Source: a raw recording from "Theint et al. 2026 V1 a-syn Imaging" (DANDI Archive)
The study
Lewy body dementias involve alpha-synuclein aggregates in cortical neurons and impaired visual perception. The authors inject primary visual cortex (V1) of Thy1-jRGECO1a mice with alpha-synuclein pre-formed fibrils, which seed aggregates, or a control solution, and image awake mice through a cranial window over the following months.

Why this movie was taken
It is one of many recordings of spontaneous and visually evoked activity. Here the head-fixed mouse faces a black screen, 5 months after injection; the file does not say which injection it received. The field is in upper layers of V1. jRGECO1a (red indicator, shown in grey) brightens in neurons and their processes when they fire; aggregates are not reported. Left: fluorescence. Right: rise above each pixel's 30th percentile in this clip (black 0%, white +60%); its faint flickering grain is photon noise. The 59.6 s excerpt has 150 frames, 0.4 s apart, each averaging 4 raw frames, so brief events are blurred. Frames were rigidly aligned; motion in depth remains and bleaching is uncorrected. Pixels are 1.1 µm, so each panel is about 410 µm wide. Nobody chose the recording for its content; it may be uneventful.

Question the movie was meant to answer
What spontaneous activity, if any, occurs in this field without a visual stimulus, and where and when?

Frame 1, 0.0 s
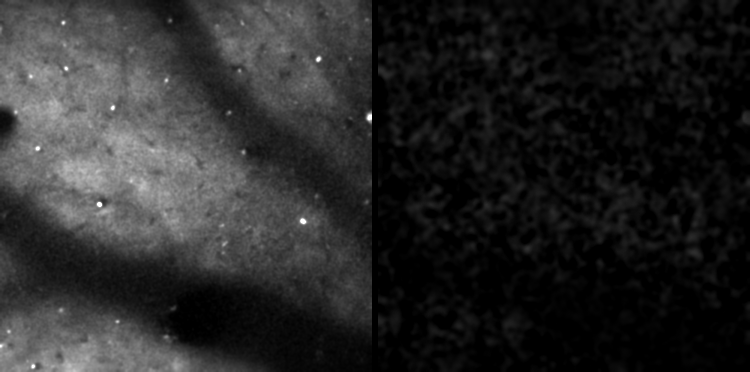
This is a shallow slab of awake mouse V1 made mostly of neuropil, the felt of dendrites and axons through which cortical neurons exchange signals. jRGECO1a fills these processes as a diffuse, mottled glow, with few clear cell bodies, so the plane probably lies in layer 1 or at the top of layer 2, where apical tufts of deeper pyramidal cells meet long-range axons. Two broad dark bands are probably pial vessels, whose blood carries no indicator and absorbs light from the tissue beneath; the dim light over them is probably out-of-focus neuropil. The dark disc at one edge may be a vessel diving into cortex. The small, intensely bright puncta could be lipofuscin or jRGECO1a trapped in lysosomes, which is known for this sensor (PMC4846379); they do not identify alpha-synuclein aggregates.

When a neuron fires, calcium enters through voltage-gated channels and binds the sensor, which brightens within tens of milliseconds. The signal then falls by half in about 0.11 to 0.18 s in V1 somata of Thy1-jRGECO1a mice (PMC6181368), so anything lasting several frames here needs continued firing or another cause. Without visual input, V1 still fires through recurrent, thalamic and arousal-related drive, and the recording asks what of that appears here.

At this moment the network is near its own baseline: the rise map holds only faint grain, with no cell, dendrite or patch of neuropil standing out. Weak or sparse firing could still be hidden in that noise.

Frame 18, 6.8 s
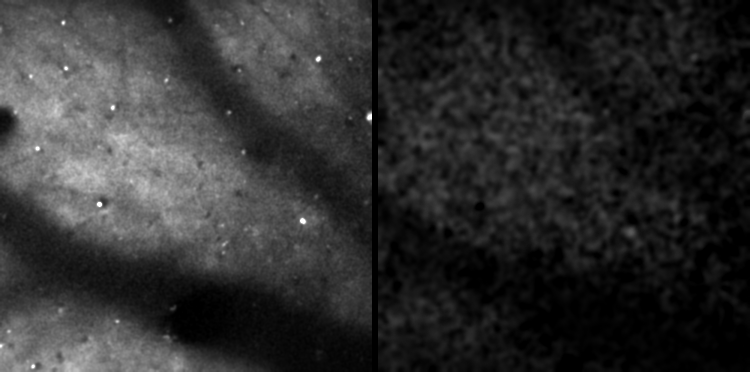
The neuropil moves from a quiet spell into a weak, widespread rise in calcium, probably because many axons and dendrites fire loosely together. The quiet spell runs from 2.8 to 5.2 s, at its lowest 2 to 3% under baseline, so the denser grain at 0.0 s was slightly above the true floor, not at it. The rise comes in two steps. By 5.6 s the neuropil brightens first in the strip below the larger vessel and at the end of the tissue between the vessels farthest from the dark disc, by 5 to 6%, while tissue near the disc is up only about 2%. It eases at 6.4 s, and by 6.8 s the broad patch between the vessels is strongest, at 8 to 9%. This could be activity shifting across the cortex, but a few frames cannot establish a travelling wave.

One compact spot stays raised from 5.6 to 6.8 s, perhaps a dendrite or small soma. The faint light over the vessels rises by a similar fraction, as expected if it is out-of-focus neuropil, so the vessels do not separate calcium from other causes. More useful is that one intense punctum in the active patch does not rise with its surroundings, which fits trapped, calcium-insensitive material and argues against a general change in brightness. An arousal change could drive such a rise in awake mice, though a small depth shift could contribute.

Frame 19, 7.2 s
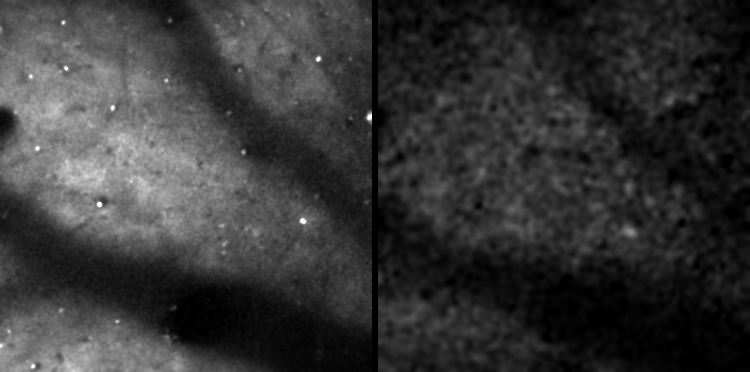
The neuropil's calcium rise is still building, and it now involves tissue on all sides of the vessels. The patch between the vessels climbs to about 10-12%, while the tissue beyond the smaller vessel and the strip below the larger one reach nearly 9% in the same 0.4 s. This near-simultaneous gain fits a shared drive, such as arousal-related or long-range input reaching many axons and dendrites together, better than a front crossing the field, although a faster wave would be blurred here.

The compact spot strengthens to 25-30%, more than twice its surroundings, and it has been raised in all five frames since 5.6 s. That makes a real local calcium signal more likely than noise, probably in a dendrite or small soma. A short streak beyond the smaller vessel could be an active dendrite, but one frame is not enough. The intense puncta rise much less than the tissue around them, which argues against a uniform gain in brightness. The fine structure matches its usual appearance slightly less well in this frame, so a small displacement may add to the rise.

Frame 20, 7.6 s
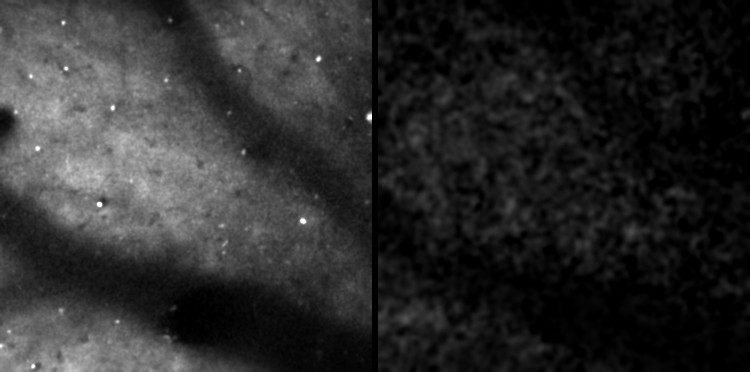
The neuropil's shared calcium rise collapses, making 7.2 s its peak so far: between the vessels it falls within 0.4 s from 10-12% to about 6%. Loosely synchronous firing probably dropped sharply, letting neurons pump and buffer calcium away. In Thy1-jRGECO1a neurons the signal halves in 0.11 to 0.18 s (PMC6181368), so one frame leaves ample time for this loss; if anything, the remainder suggests that some firing continues.

The decline is not quite even: tissue beyond the smaller vessel is nearly back to baseline at about 2%, while the patch between the vessels and the strip below the larger one keep 5 to 6%. The compact spot fades with its surroundings but stays faintly raised, consistent with a decaying transient in one dendrite or small soma. The short streak has vanished, so it remains unconfirmed as a dendrite. No change in fine structure accompanies the fall that would call for a new shift in depth, although a slight displacement around the peak remains possible.

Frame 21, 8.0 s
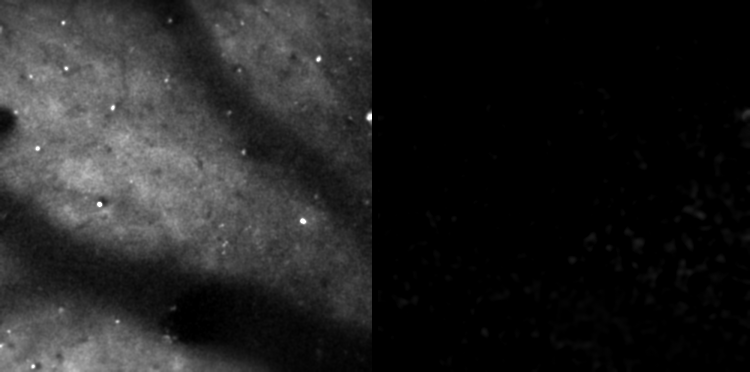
The neuropil drops 3 to 6% below its baseline across almost the whole field, so ongoing firing may have briefly fallen under its usual level right after the shared burst. The baseline is itself a percentile of this clip and includes some ongoing activity, so a quieter network can pass beneath it, and jRGECO1a is fast enough for the fall. The rise map therefore loses even its grain, which survives mainly at the far end of the tissue between the vessels, where the drop is smallest, and faintly over the larger vessel.

A shift in depth, common when head-fixed mice move, is the main alternative, but here the fine dark gaps, streaks and puncta look much as they did before, and any sideways shift is under 0.1 µm. The light over both vessels dims by a similar fraction, so the change is not confined to in-focus processes; out-of-focus neuropil falling silent would do this, and so would a brief loss of collected light. Small puncta also look a little dimmer, which keeps the optical explanation open. Neither vessel visibly widens. The compact spot is gone.

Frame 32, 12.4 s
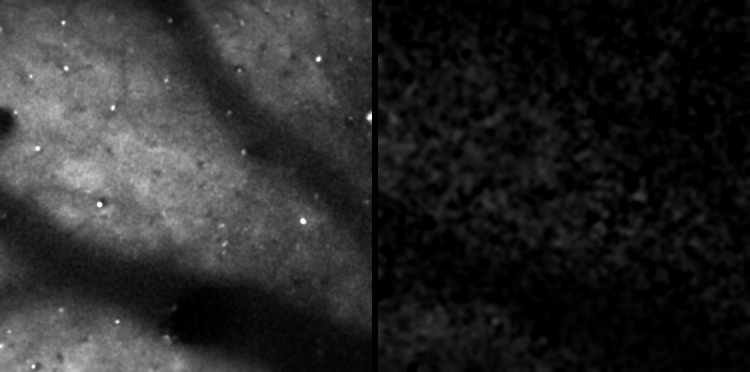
A few neuronal processes fire locally while the neuropil around them stays near rest. At 9.2 s an oblique process between the vessels lights up, by about 20%. At 9.6 s part of it is still bright and two more spots join within about 55 µm, rising perhaps 20-30%; by 10.0 s only a trace remains in the first, and by 10.4 s they are gone. One of the later spots was already raised at 8.4 and 8.8 s, so they share a peak without starting together. They are probably branches of one apical tuft crossing this plane, or dendrites of a few neurons sharing input; in V1 layer 5 neurons, tuft branches of one cell are highly correlated even in darkness (PMC6974354). The lowest spot is a thin streak beside an intense punctum; the streak brightens while the punctum keeps its shape, so movement is a poor explanation.

The neuropil was back at baseline by 8.4 s. At 12.0 s it drops again, by roughly 4% in the tissue between the vessels, then rises within one frame to 3-4% at 12.4 s across much of the field. The fine structure does not visibly change at either moment, so lower and then higher shared firing is plausible, though a change this small could still be optical.

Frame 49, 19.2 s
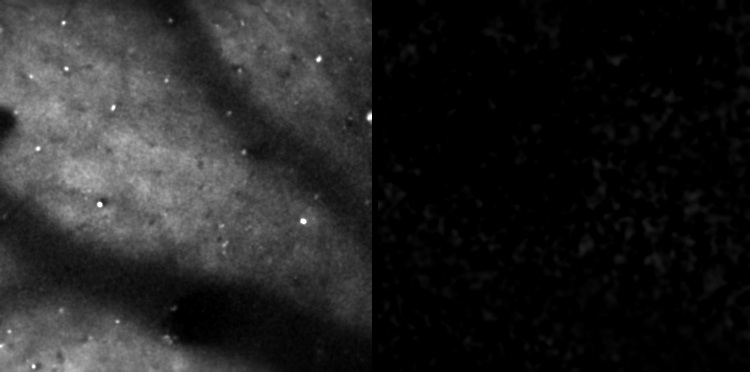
The neuropil stays near rest, with weak, loosely shared calcium changes and no neuron or dendrite clearly firing. The rise of 12.4 s lasts to 13.2 s and has largely gone by 13.6 s; its 1.2 s exceeds the sensor's own decay, so if it is calcium, firing was kept up. From about 15 to 17 s the tissue between the vessels and the strip below the larger vessel rise again by only 2 to 4%, with almost no gain beyond the smaller vessel. By 18.0 s this has faded. Scattered axons and dendrites may be sharing weak recurrent or arousal-related input, but a depth drift could produce a change this small.

At 19.2 s the neuropil drops about 2 to 3% below baseline across most of the tissue, less toward the far end, much as at 8.0 and 12.0 s. The fine structure keeps its usual appearance in this frame, and a sideways shift of about 0.2 µm has only begun. A dip in ongoing firing is therefore as plausible as displacement, and the movie cannot decide between them.

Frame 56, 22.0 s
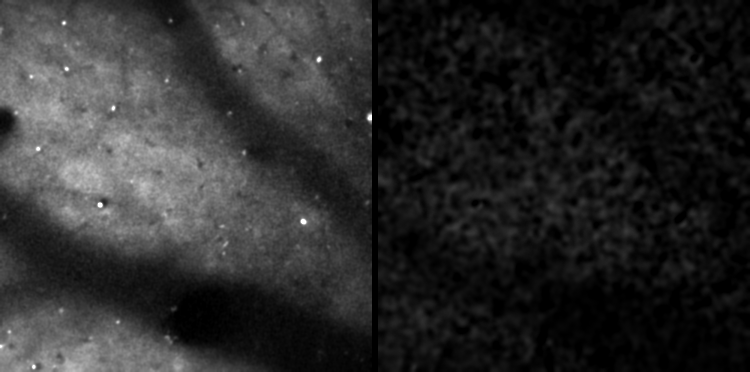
The neuropil returns from its dimmed state to rest and then edges slightly above it, with no neuron or dendrite clearly firing. The recovery is uneven: it reaches baseline at 19.6 s, slips by 1 to 2% at 20.0 s in the tissue farthest from the larger vessel, and is back across most of the field by 20.8 s. The brain also moves sideways by about 0.2 µm at 19.6 s and stays there, so a slight change of plane may contribute to these small steps, although the mouse's movement itself is not recorded here.

From 21.2 to 22.0 s, the neuropil holds a faint, diffuse rise of 3 to 4%, a little stronger between the vessels at the end. The light over the vessels rises at least as much, probably as out-of-focus neuropil, while the intense punctum beside the larger vessel does not rise. Many axons and dendrites may be sharing weak arousal-related or recurrent input, but a small depth offset could give the same rise. A slightly brighter patch between the vessels at 19.6 s does not persist, so it is not a confirmed calcium event.

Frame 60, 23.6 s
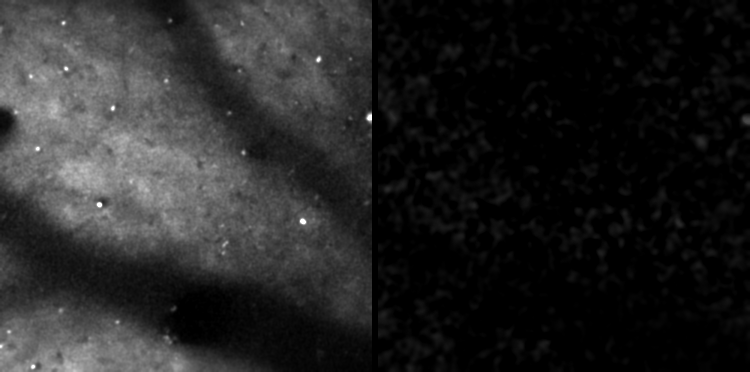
The neuropil's weak calcium rise fades and the network settles at baseline. From 22.0 to 22.8 s the 3-4% rise sinks back to about 1%, more slowly than jRGECO1a's own decay, which fits loosely shared firing tapering off, though slow drift could do the same. A partial return to about 2% at 23.2 s, strongest near the larger vessel, lasts a single frame and is too weak to call an event.

At 23.6 s the neuropil is back within 1% of baseline, slightly lower in the middle of the tissue between the vessels and level near the dark disc. The rise map looks emptier there, but this is ordinary rest and no real drop in activity. The brain moves sideways by about 0.2 to 0.5 µm between 22.4 and 23.6 s, and the intense punctum at the field's edge registers as raised, so a slight displacement accompanies the change. No individual dendrite or soma clearly fires.

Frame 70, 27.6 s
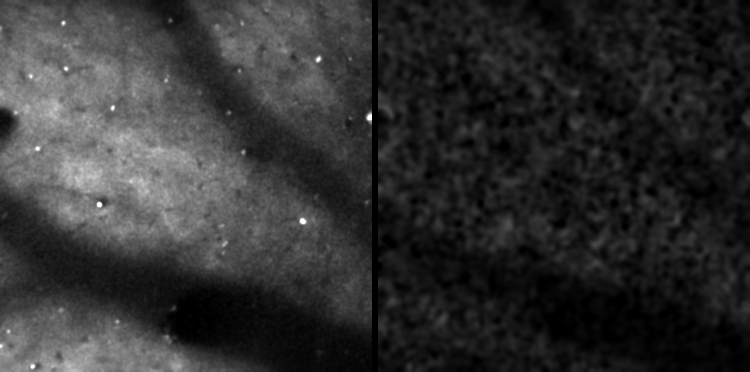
Two neuronal processes fire again at sites that have flashed before, and the neuropil then begins a broad calcium rise. At 26.8 s two compact spots about 155 µm apart brighten by roughly 20% and are gone by 27.2 s. One is the spot that stayed raised from 5.6 to 7.6 s; the other is the thin streak beside the intense punctum that flashed at 9.6 s, and again the punctum keeps its shape. Repeated flashes in fixed places make dendrites or small somata much more likely than noise or movement edges, and they show that these processes fire intermittently without a visual stimulus.

The neuropil is near rest until 26.0 s, rises to 3-4% at 26.4 and 26.8 s, eases, and reaches 5 to 8% on all sides of the vessels by 27.6 s. Many axons and dendrites may be firing loosely together under recurrent or arousal-related drive. However, the tissue starts to move out of its usual plane at the same time: fine structure begins to change between 27.2 and 27.6 s, and a thin arc registers at the edge of the dark disc. Displacement and firing therefore cannot be separated in this rise.

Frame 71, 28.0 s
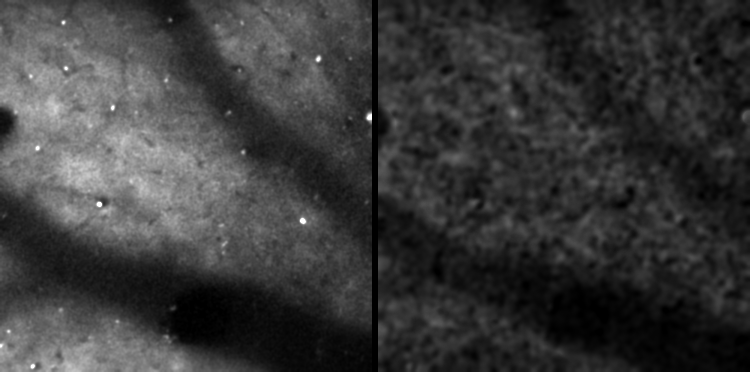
The neuropil's broad rise strengthens within 0.4 s to 9-11% on all sides of the vessels, about the level at 7.2 s, while the brain is clearly moving. Many axons and dendrites may be firing loosely together, but the rise coincides with a shift to a slightly different plane. Dark gaps and streaks, perhaps capillaries or unlabelled processes, become crisper and some appear as dark pits in the rise map, and the intense punctum near the larger vessel has a paired bright and dark edge, the signature of a sideways shift. Axial shifts of several microns do occur in awake, behaving mice and change brightness on their own (PMC7318612). The light over both vessels brightens by about 13%, slightly more than the tissue, so the vessels give no independent support for a calcium signal. The size of the calcium rise is therefore uncertain.

One compact spot between the vessels rises about 25%, with a weaker one about 30 µm away. The stronger does not coincide with a bright punctum, so it may be an active dendrite or small soma, or a small structure carried into focus; the weaker borders a dark streak and could be a movement edge. Neither is confirmed by one frame.

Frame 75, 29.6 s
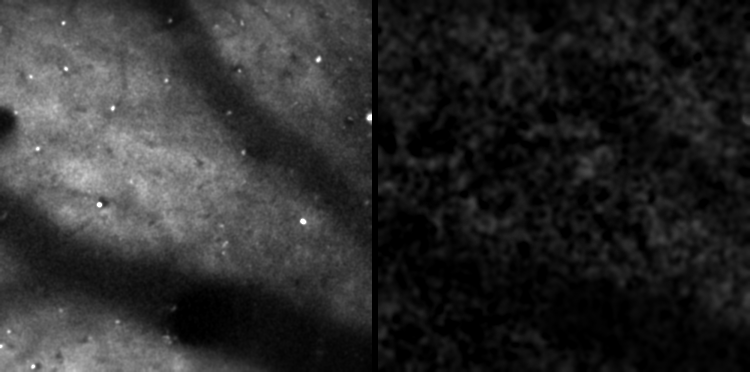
The neuropil sustains its broad rise of 8 to 10% for about 1.2 s more, then loses most of it in a single step while the brain is still displaced. Because the rise far outlasts the sensor's decay, any calcium part of it needed continued, loosely shared firing of axons and dendrites. But the tissue also stays in its altered plane throughout: the changed pattern of shadows and puncta peaks at 28.4 to 28.8 s and holds to 29.6 s, so a depth offset could have kept much of the signal raised.

By 29.6 s the strip below the larger vessel is almost at baseline and the tissue near the dark disc is down to about 3%, while 5 to 7% remains toward the far end and beyond the smaller vessel. The displacement is hardly smaller in this frame than at 29.2 s, so brightness does not simply follow position, and less firing probably contributes to the fall.

The 28.0 s spot is gone by 28.4 s although the tissue remains displaced, which favours a brief calcium transient over a structure brought into focus. Several other spots appear for one frame at 28.4 s, and none can be told from moving structure.

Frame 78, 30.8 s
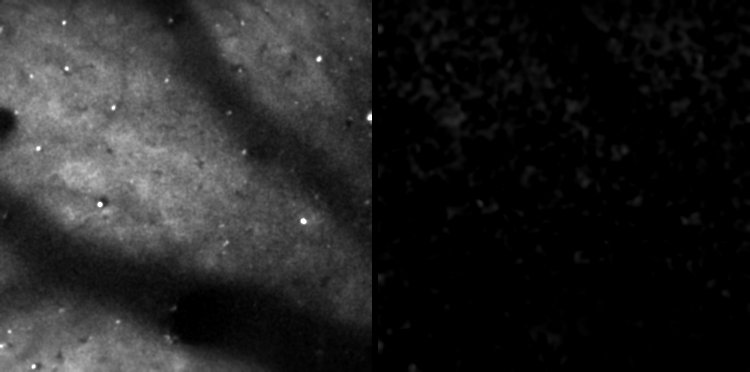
The neuropil's calcium rise dwindles over about 0.8 s, then passes below baseline as the brain moves back toward its usual position. From 29.6 to 30.4 s the residue fades unevenly, lingering at about 6% at 30.0 s toward the far end between the vessels. That is slower than sensor decay alone, so firing probably tapered, or the plane returned gradually; the altered pattern of shadows and puncta is in fact relaxing over these frames. By 30.8 s the strip below the larger vessel and the far end are 3 to 4% below baseline, while tissue beyond the smaller vessel and near the dark disc is about level. The fine structure is close to normal by then, so a new shift does not explain the drop; lower ongoing firing or a brief loss of light could.

A compact spot about 65 µm from the dark disc, away from any bright punctum, brightens by about 17% at 30.4 s and has almost gone at 30.8 s. It lies along a faint curved process in the fluorescence, so it is probably a dendrite. A soft central patch from 29.6 to 30.4 s does not stand clear of the noise.

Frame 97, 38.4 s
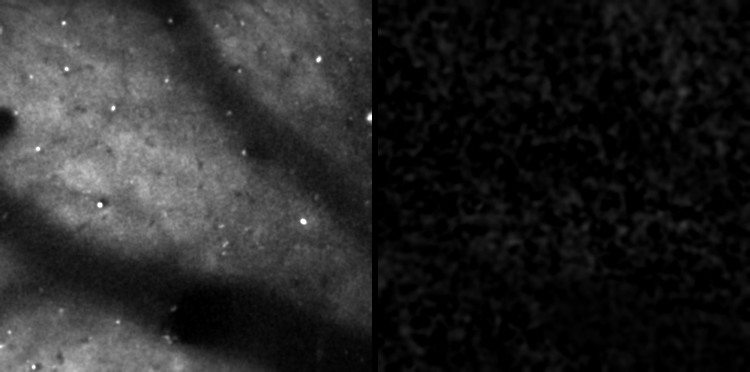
The neuropil falls to its lowest level of the clip so far, recovers, and later makes one weak, broad calcium rise. The dimming deepens from 30.8 to 31.6 s, when the tissue lies 4 to 8% below baseline, then reverses to 1 to 4% above it by 32.4 s. The fine structure is close to its usual pattern at the trough, and compact bright puncta do not clearly dim with the tissue, so a pause in ongoing firing after the long rise fits better than displacement or a general loss of light. An arc at the edge of the dark disc at 32.0 s still points to a slight offset.

At 32.8 s the curved process about 65 µm from the dark disc brightens again by about 15%, in the place where it flashed at 30.4 s. The repetition makes a dendrite with brief calcium transients likely.

At 35 to 36.4 s the neuropil rises by roughly 3% on all sides of the vessels; many axons and dendrites may share weak recurrent or arousal-related drive. It is 1 to 2% below baseline in most tissue at 37.2 s and near rest by 38.4 s. A compact spot between the vessels at 36.0 s, about 25 µm from a bright punctum, could be a dendrite, but it lasts one frame.

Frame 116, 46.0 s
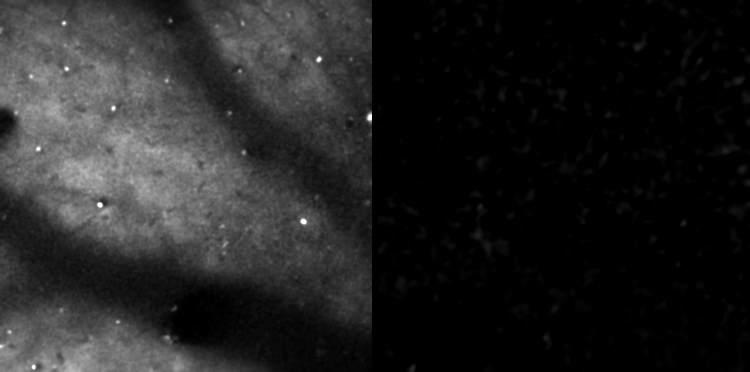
The neuropil swings between rest, one weak broad calcium rise and two small dips, with no single dendrite or soma clearly firing. It is slightly above rest at 39.6 s, drops 1 to 3% below baseline from 40.0 to 40.8 s, mainly in the tissue nearer the larger vessel, and is back by 41.2 s. At 44.4 to 44.8 s, tissue between the vessels and beyond the smaller one rises by about 4 to 5%, so many axons and dendrites may be firing loosely together under weak recurrent or arousal-related drive. The light over the vessels rises as much, and is probably out-of-focus neuropil.

By 46.0 s the tissue is 2 to 4% below baseline and the rise map is almost empty. The fine structure does not change with this fall, so a new depth shift is not supported. jRGECO1a decays fast enough for the loss, and the baseline includes some ongoing firing, so a brief lull in the network could carry the signal beneath it. Similar rise-then-dip sequences ended at 8.0, 31.6 and 37.2 s; they may reflect a quiet period following shared activity, but arousal was not measured. Slow blood-volume changes could also dim the tissue, though no vessel visibly widens.

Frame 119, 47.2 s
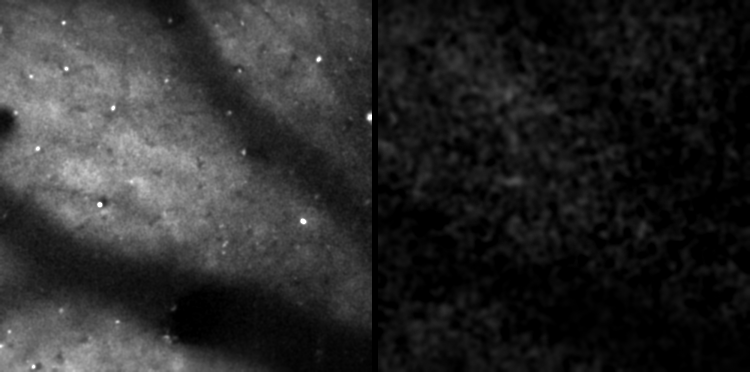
The neuropil recovers from its dimmed state and goes straight into another weak, broad calcium rise. At 46.4 s the tissue nearest the dark disc is still about 4% below baseline, while the middle and far end are down about 2%. It is at rest by 46.8 s. By 47.2 s it is up by roughly 5% between the vessels on the dark-disc side, by 3 to 4% beyond the smaller vessel and in the strip below the larger one, and hardly at all at the far end. Many axons and dendrites may be firing loosely together, with the strongest gain where the preceding dip was deepest; nothing in the fine structure indicates a large shift.

A bent streak about 20 µm long brightens by about 17% at 47.2 s, some 45 µm from the intense punctum beside the larger vessel. It is the process that lit up at 9.2 and 9.6 s, and it has the same shape. A small bright point at its end is present throughout the movie and is not newly in focus. A repeated flash along a fixed, elongated structure is best read as a calcium transient in a dendrite.

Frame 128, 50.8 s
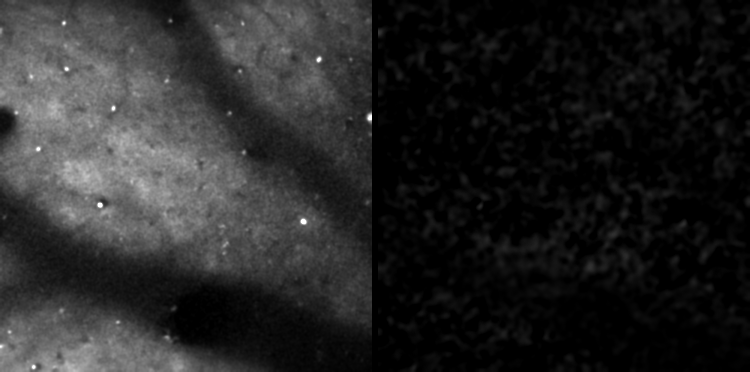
The neuropil's weak, broad calcium rise peaks and fades back to baseline. At 48.0 s it reaches about 6% near the dark disc, in the middle of the tissue between the vessels and beyond the smaller vessel, but only 2 to 3% in the strip below the larger one and at the far end. The intense punctum shows as a dark pit, so this is not a uniform gain in brightness. The rise persists at 3 to 5% in the same tissue to 48.8 s and is near 1 to 2% by 49.6 s, so many axons and dendrites probably kept firing loosely together for far longer than the sensor's decay.

The streak seen at 47.2 s brightens again at 48.8 s in the same place, by about 20%, after being absent at 48.0 and 48.4 s, and leaves a faint trace at 49.2 s. With its flash at 9.2 to 9.6 s, it is probably a dendrite firing repeatedly.

At 50.8 s the neuropil is within about 1% of baseline, not below it. A faint band along the larger vessel's border and an edge on the intense punctum register as raised, together with a sideways shift of about 0.3 µm, so the brain is slightly displaced.

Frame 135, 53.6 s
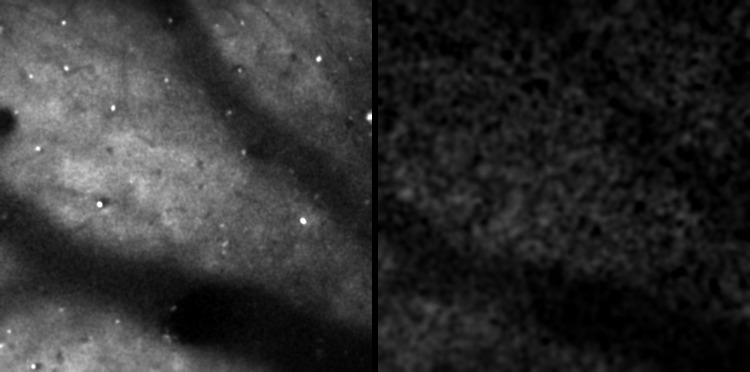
The neuropil rests at baseline and then enters another weak, broad calcium rise. From 51.2 to 52.8 s it stays within about 2% of baseline. A faint band along the larger vessel's border persists to about 52.4 s while a sideways offset of about 0.3 µm is held, so the brain is slightly displaced through this quiet stretch. The neuropil then rises within 0.4 s to 3-4% across most of the tissue by 53.2 s. By 53.6 s it is at about 6% between the vessels and about 8% in the strip below the larger one, with less beyond the smaller vessel.

Many axons and dendrites are probably firing loosely together. The near-rest frames beforehand rule out a simple rebound from a dip. Still, dark streaks look crisper at 53.6 s, the pattern of fine structure begins to change as it did at 28 s, and the light over the larger vessel rises by about 10%, so displacement probably contributes.

A compact spot at the larger vessel's border, about 80 µm from the dark disc, appears only at 53.6 s and is unconfirmed as a dendrite.

